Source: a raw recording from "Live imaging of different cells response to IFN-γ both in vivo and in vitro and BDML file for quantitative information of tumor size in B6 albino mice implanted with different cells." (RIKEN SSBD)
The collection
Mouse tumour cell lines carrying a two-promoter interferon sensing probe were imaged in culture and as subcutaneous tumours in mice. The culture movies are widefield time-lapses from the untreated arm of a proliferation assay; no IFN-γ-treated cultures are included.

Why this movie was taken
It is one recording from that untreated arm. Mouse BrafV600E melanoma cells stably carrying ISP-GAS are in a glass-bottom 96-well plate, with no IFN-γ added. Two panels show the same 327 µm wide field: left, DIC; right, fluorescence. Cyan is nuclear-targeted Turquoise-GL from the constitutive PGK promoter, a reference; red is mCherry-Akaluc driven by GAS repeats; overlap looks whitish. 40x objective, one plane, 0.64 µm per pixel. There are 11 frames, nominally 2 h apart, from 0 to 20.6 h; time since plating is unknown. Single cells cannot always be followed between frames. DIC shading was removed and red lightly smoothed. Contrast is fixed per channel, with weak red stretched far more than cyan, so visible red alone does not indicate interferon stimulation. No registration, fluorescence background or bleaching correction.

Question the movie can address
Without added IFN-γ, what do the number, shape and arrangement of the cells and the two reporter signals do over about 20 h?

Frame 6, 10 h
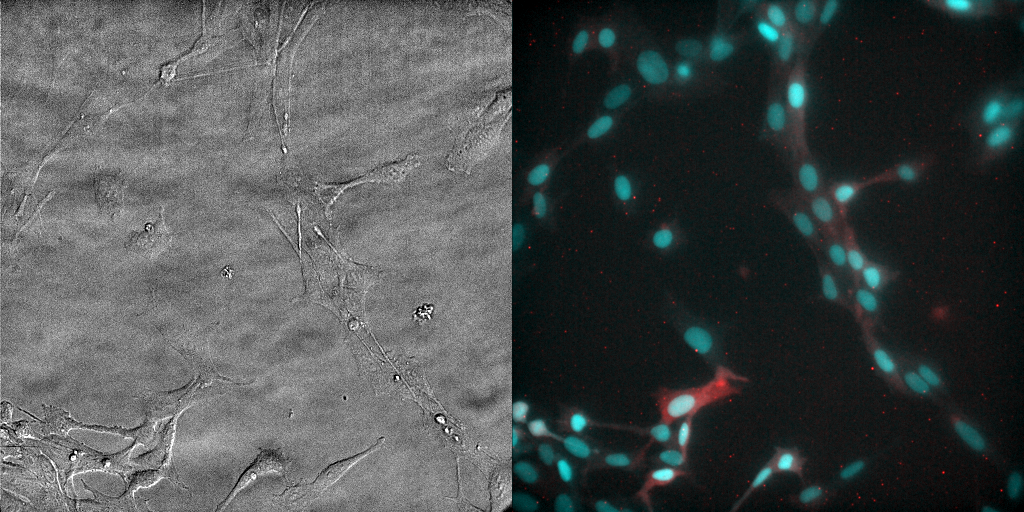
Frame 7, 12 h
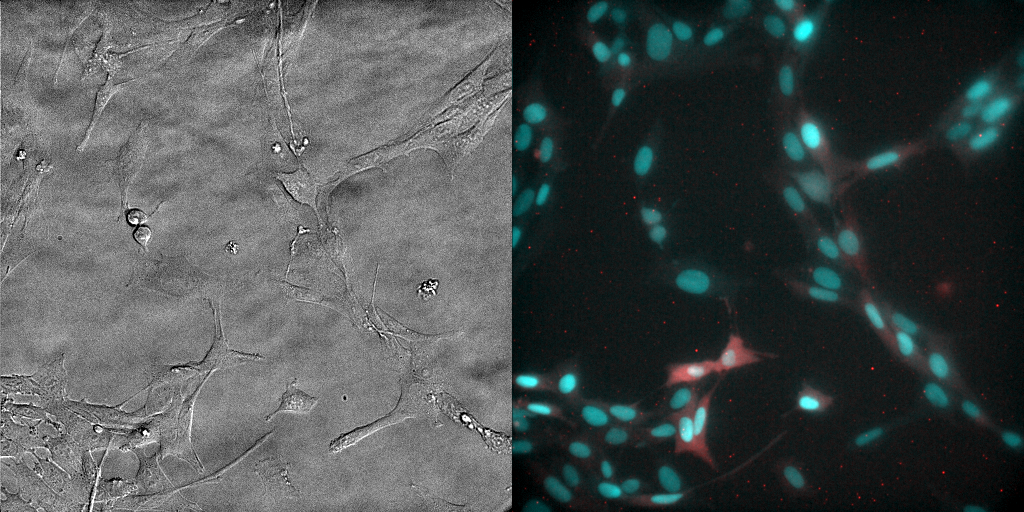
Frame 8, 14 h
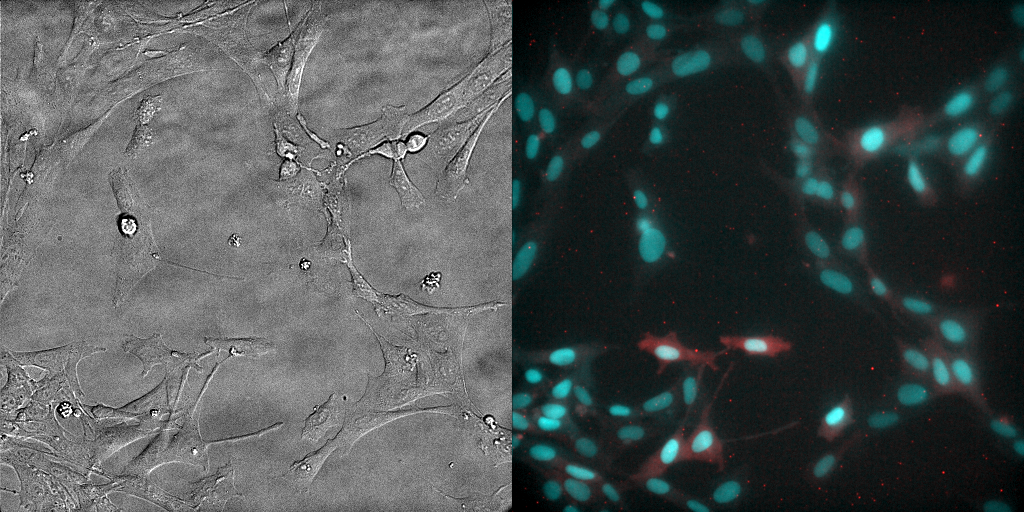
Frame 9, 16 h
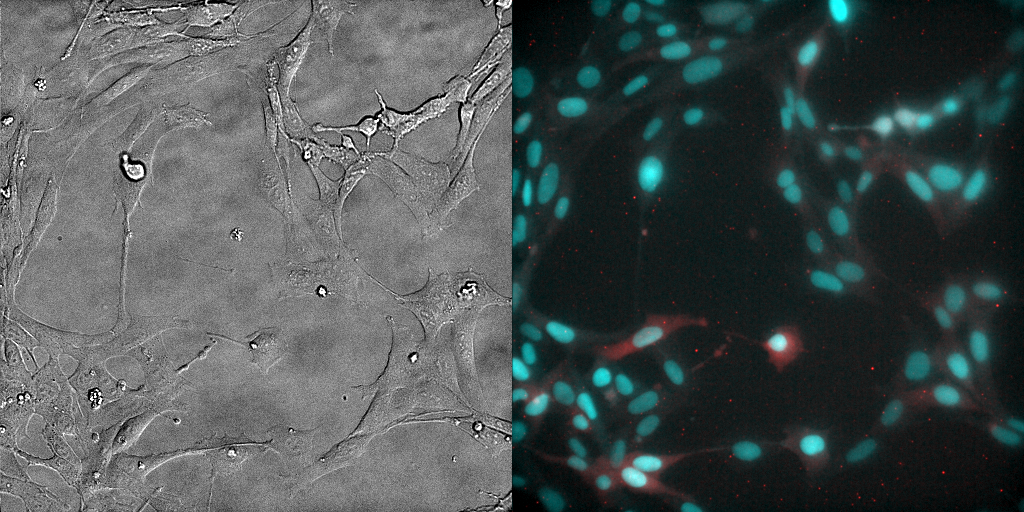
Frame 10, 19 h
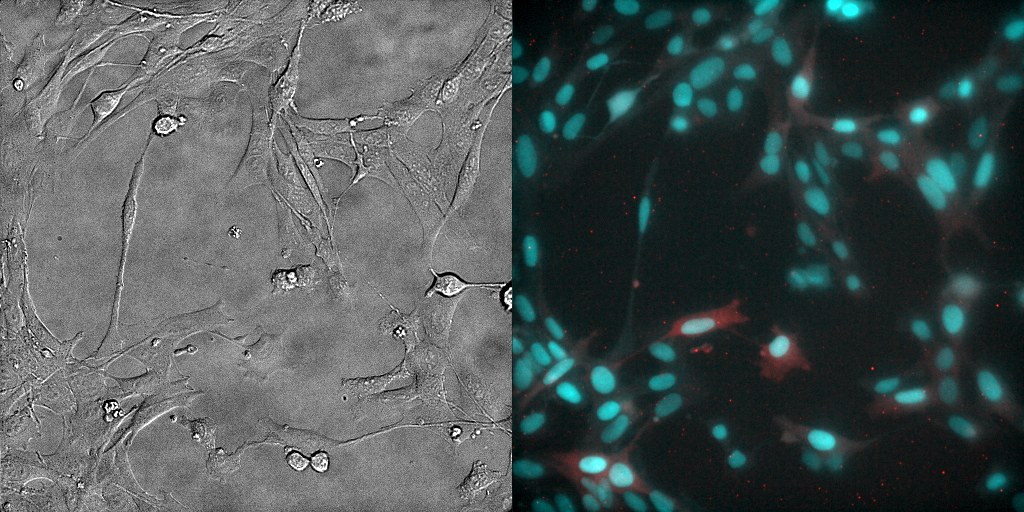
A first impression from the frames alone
A high GAS-mCherry state persists through a probable division without IFN-γ. Seen: one very bright mCherry cell at 10 h becomes two similarly bright bodies at 12 h, and both stay much brighter than almost all neighbours to 21 h, while spread or compact. Established: stable mCherry is partitioned at division, so passive inheritance alone should leave each daughter with about half the parent's total. Inference: two daughters that stay so bright fit continued synthesis (higher copy number, a favourable insertion site, or cell-intrinsic STAT1 activity) better than pure carry-over. A heritable tonic-STAT state would matter because such cells might respond differently to IFN-γ. The link back to 0 h is weak because of field shifts and gaps in view.

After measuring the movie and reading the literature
Two bright daughters share their mother's red protein
A melanoma cell unusually rich in a red interferon-reporter protein divided into two daughters that stayed among the reddest cells in view for 8 hours, but each began with about half the mother's red and gained little afterwards, so sharing out existing protein is enough to explain this one case.

What cannot be tested comes first. The movie holds no measure of STAT activity, reporter half-life, copy number or bleaching, so the cause of a bright cell cannot be settled. What follows rests on one division in this movie and two in another.

At 10.6 h one untreated melanoma cell has the highest nuclear red GAS-reporter signal among 57 nuclei, with a red-to-Turquoise ratio about twice the median. Two hours later there are two small-nucleated bodies joined by a waist, which then separate. Both remain among the three reddest wherever segmented. The first reader's observation is confirmed.

The inference is not supported. Undiminished brightness was read as a sign of continued synthesis, but brightness on screen is concentration, and a cell that splits volume and protein together keeps it. Total red does halve: 232 in the mother, 111 and 113 in the daughters. Halving alone decides nothing, because a synthesising cell halves too. The later gain is more telling: 6 to 12 % in 8 h for red, 46 to 50 % for Turquoise. Over the first 6 h the pair gained 3 to 8 %, while an isolated dimmer cell gained 20 to 48 % and a neighbouring reddish pair 22 to 36 %. These two need no special drive, and this pair shows less gain than either. Sharing of an existing long-lived pool is the simplest account.

Several results go against a purely passive reading. The sum rises a little. The control cells gain red, so basal synthesis exists in this line. In s154 two bright cells gained red before division, and their 4 bright daughters gained some after it, though those outlines touch neighbours. Red lags Turquoise across all three fields, so bleaching or turnover could hide synthesis here. If the mother descends from a lower-edge cell at 0 h, she gained much red first, but that link is not shown.

Why the mother was bright is unknown. Turquoise is only moderately raised, so copy number alone is insufficient; unequal position effects after piggyBac transfection and selection, an earlier burst, or STAT activity would fit.

The source paper, PMC10511040, used such films to count nuclei and does not mention red through division in the text read. The nearest opened paper, PMC4274012, already showed that stable reporters keep lineages alike and that unstable ones do not. Left as new is only one example with this reporter. Its practical use is a caution: red in one frame can record past activity as well as present.

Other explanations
1. Stable high reporter expression from a favourable insertion or high copy number, with synthesis hidden by turnover or bleaching (about 23 % as cause of persistence). For: mother ranks 6th of 57 for Turquoise; red and Turquoise correlate (rank 0.45-0.70, this movie); s154 cells high in both colours gain red. Against copy number alone: ratio 2.2-3.2 times the field median. Against: this pair gained less red than both comparison objects. Unequal position effects on the two promoters are untested.

2. Heritable cell-intrinsic STAT1/GAS activity (about 7 %). For: high ratio in mother and both daughters, and bright nuclei tend to sit near bright nuclei (mutual nearest neighbours, r = 0.46-0.48 in frames 6-11, spacing under 26 px), though haze, shared surroundings or clonal insertion do the same. Against: red/Turquoise falls 27 %, and no STAT readout.

3. Thickness, focus or rounding (about 3 %). Against: total red holds while the cells spread and compact.

4. Display artefact or a mistaken division (about 2 %). Against: two small nuclei, waist, conserved red (232 to 223) and Turquoise (116 to 111). One caution: mitosis was not caught.

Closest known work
Nearest, opened by passages: PMC4274012 (Corre et al. 2014). Human cell clones with stable YFP/CFP were filmed over several cycles; mother cells and descendants keep the same colour, high cells give high lineages, and the memory is lost when mRNA and protein are destabilised. Same: high reporter level in both daughters. Different: constitutive reporters, dense sampling, and steady fluorescence gain through the cycle, which this pair shows only weakly. What is left as new: one example with a GAS-driven reporter in an untreated melanoma line, no new mechanism.

PMC6418128 (opened by passages; Phillips et al. 2019): short-lived reporters in mouse ES cells. Sister similarity just after division is explained by partitioning; mean transcription is also passed on. This is the kind of test missing here.

PMC10511040 (opened): the reporter and its population responses only.

PMC10350821 (abstract only): heritable memory after IFN-γ exposure; needs prior IFN-γ.

PMC13307960 (abstract only): heritable expression states in TLR signalling; different pathway.

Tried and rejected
Automatic nuclear segmentation missed the frame-7 daughters; seeded watershed at three thresholds and three background levels was used. A fixed threshold merged the mother with neighbours. The isolated control cell was lost at frame 11 (outline collapsed), so controls are compared over frames 7-10 only. Tracing to 0 h left open: edge cells measure only 65-99 red against 232 in the mother, which means either strong gain, cropping and vignetting, or the wrong cell. Debris as bleaching standard too weak. Neighbour similarity cannot separate lineage from haze.

Processing: the movie is 8-bit, smoothed, fixed-contrast and unregistered. Smoothing and contrast do not create a halving with a conserved sum. Clipping at zero or a background error of a few units could change a gain of 6-12 %, which is why it is called small rather than zero. One focal plane can lose light from thick cells. The 2 h sampling hides mitosis itself. Stage jumps break the link to 0 h.

Searches in checks returned no paper on inheritance of a GAS reporter without IFN-γ.

